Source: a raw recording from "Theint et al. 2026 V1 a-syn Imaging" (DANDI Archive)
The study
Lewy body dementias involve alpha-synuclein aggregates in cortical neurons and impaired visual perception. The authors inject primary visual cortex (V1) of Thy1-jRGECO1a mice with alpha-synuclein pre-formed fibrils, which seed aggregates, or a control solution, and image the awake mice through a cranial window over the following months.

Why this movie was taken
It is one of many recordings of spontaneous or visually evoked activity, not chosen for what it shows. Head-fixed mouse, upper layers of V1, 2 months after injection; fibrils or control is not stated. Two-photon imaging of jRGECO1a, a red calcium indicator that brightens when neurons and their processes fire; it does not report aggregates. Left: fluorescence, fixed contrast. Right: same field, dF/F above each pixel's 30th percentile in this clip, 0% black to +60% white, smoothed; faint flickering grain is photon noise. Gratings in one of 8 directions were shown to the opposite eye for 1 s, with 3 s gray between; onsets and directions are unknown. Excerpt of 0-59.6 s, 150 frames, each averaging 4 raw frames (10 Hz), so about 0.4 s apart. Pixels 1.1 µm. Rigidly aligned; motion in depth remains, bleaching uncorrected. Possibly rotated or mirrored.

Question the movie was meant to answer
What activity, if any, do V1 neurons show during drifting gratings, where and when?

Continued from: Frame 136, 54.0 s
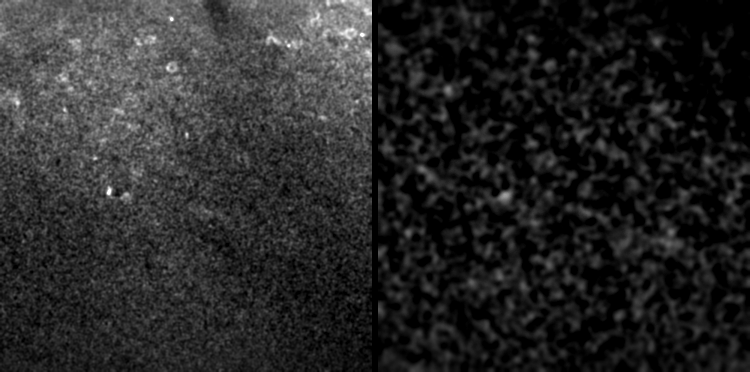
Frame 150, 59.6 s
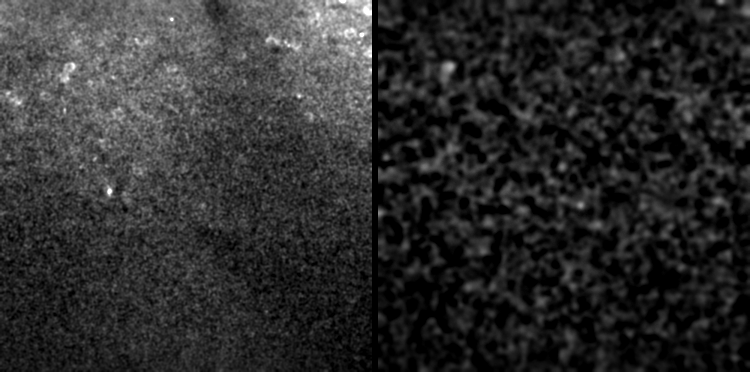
Three neurons fire together at 56.8 s, before the clip ends on weaker, scattered activity. At 54.8 s the compact signal beside the vessel brightens again while the upper neuropil is still low, so a general lift cannot explain it. The field has recovered by 56.0 s with no strong somatic event. At 56.8 s a second soma by the vessel, one at the field's edge and one across the dim tissue stand out above their surroundings. The edge cell weakens by 57.2 s, the other two are still bright then and fade at 57.6 s. The same three were active together at 24.8 s, 32.0 s earlier, one full set of eight 4 s gratings, which favours firing over a passing plane.

At 58.8 s a soma in the labelled patch rises weakly within a diffuse neuropil glow, perhaps from shared input. Another nearby brightens strongly at 59.2 s and is fading at 59.6 s, a probable short burst.

Shared events near 48.8, 52.4 and 56.8 s are roughly one grating cycle apart. Over the whole clip, patterns of active cells recur most at multiples of 4 s, and above all at 32 s, so visual driving now looks likely for part of the activity, although onsets are not recorded.

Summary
Pyramidal neurons in upper V1 take up calcium when they spike, and jRGECO1a reports this as somatic brightening. In Thy1-jRGECO1a mice its signal halves within about 0.2 s [PMC6181368], so single-frame signals can be brief bursts and signals of a second or more mean continued firing. Small groups and single cells fire in turn: three somata and a spot in dim tissue at 0.8 s, two cells at 2.0 s, then individual cells at 5.2 and 6.8 to 7.6 s. Further bursts follow at 18.8 to 19.2, 20.4, 28.8, 30.8, 32.8 to 33.2, 36.4 and 40.4 s, many from the same few neurons. Field-wide dimming recurs, but fixed tissue outlines persist, so large depth shifts are not needed to explain it.

The largest shared event runs from 48.4 to 50.0 s, and includes a local cluster of neighbours. Another follows at 52.0 to 53.6 s, passing from one group to a second, and three cells fire at 56.8 s.

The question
V1 neurons fire mostly as somatic signals scattered through the better-labelled upper tissue and along the vessel, with fewer in dim tissue, where detection is poor. Part of this activity is probably driven by the gratings. The pattern of active cells recurs at multiples of 4 s, more than in any of 2,000 shuffles of the clip, and also before 48 s alone. The same 4 s rhythm is present in three other grating recordings and absent from two spontaneous recordings of this mouse, made months later. One ring-shaped soma bursts near 5.2, 16.8, 20.4, 28.8, 33.2, 45.2, 49.2 and 52.4 s, always in the same 0.8 s of a 4 s cycle. Patterns recur most at 32 s, the time eight directions take: the group at 0.8 s returns at 32.8 s, and that at 24.8 s at 56.8 s. This suggests direction-selective responses to a repeated order.

Onsets, directions and their order are not recorded, so tuning and latency cannot be measured, and grating-evoked movement could add to the rhythm. Other bursts do not fit the cycle and may be spontaneous. Nothing here indicates treatment or an effect of aggregates.

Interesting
1. Some cells keep company. Three somata and a dim-tissue spot brighten together at 0.8 s and 32.8 s, and three of these four again at 52.8 s, and three adjacent neurons brighten at 49.2 s. Shared direction preference or local coupling could explain this. Confidence is moderate that the first group is co-active, low that it is coupled. Stimulus-timed trials and holographic stimulation could separate the two.

2. The shared events after 48 s are the strongest of the clip, and tissue outlines match slightly less well then. Rising arousal or locomotion could enlarge visual responses and move the brain. Confidence is low to moderate. Pupil and running records would test it. The accompanying field-wide lift may be neuropil, which responds reliably to gratings in mouse V1 [PMC5519560], but light collection is not excluded.

3. A very bright compact spot stays fluorescent beside a repeatedly active soma. It could be indicator in lysosomes, where jRGECO1a accumulates in Thy1 lines [PMC6181368], or autofluorescent lipofuscin. I am confident it is steady, but not what it is. Spectral imaging, an unlabelled control mouse and LAMP1 staining would distinguish these.

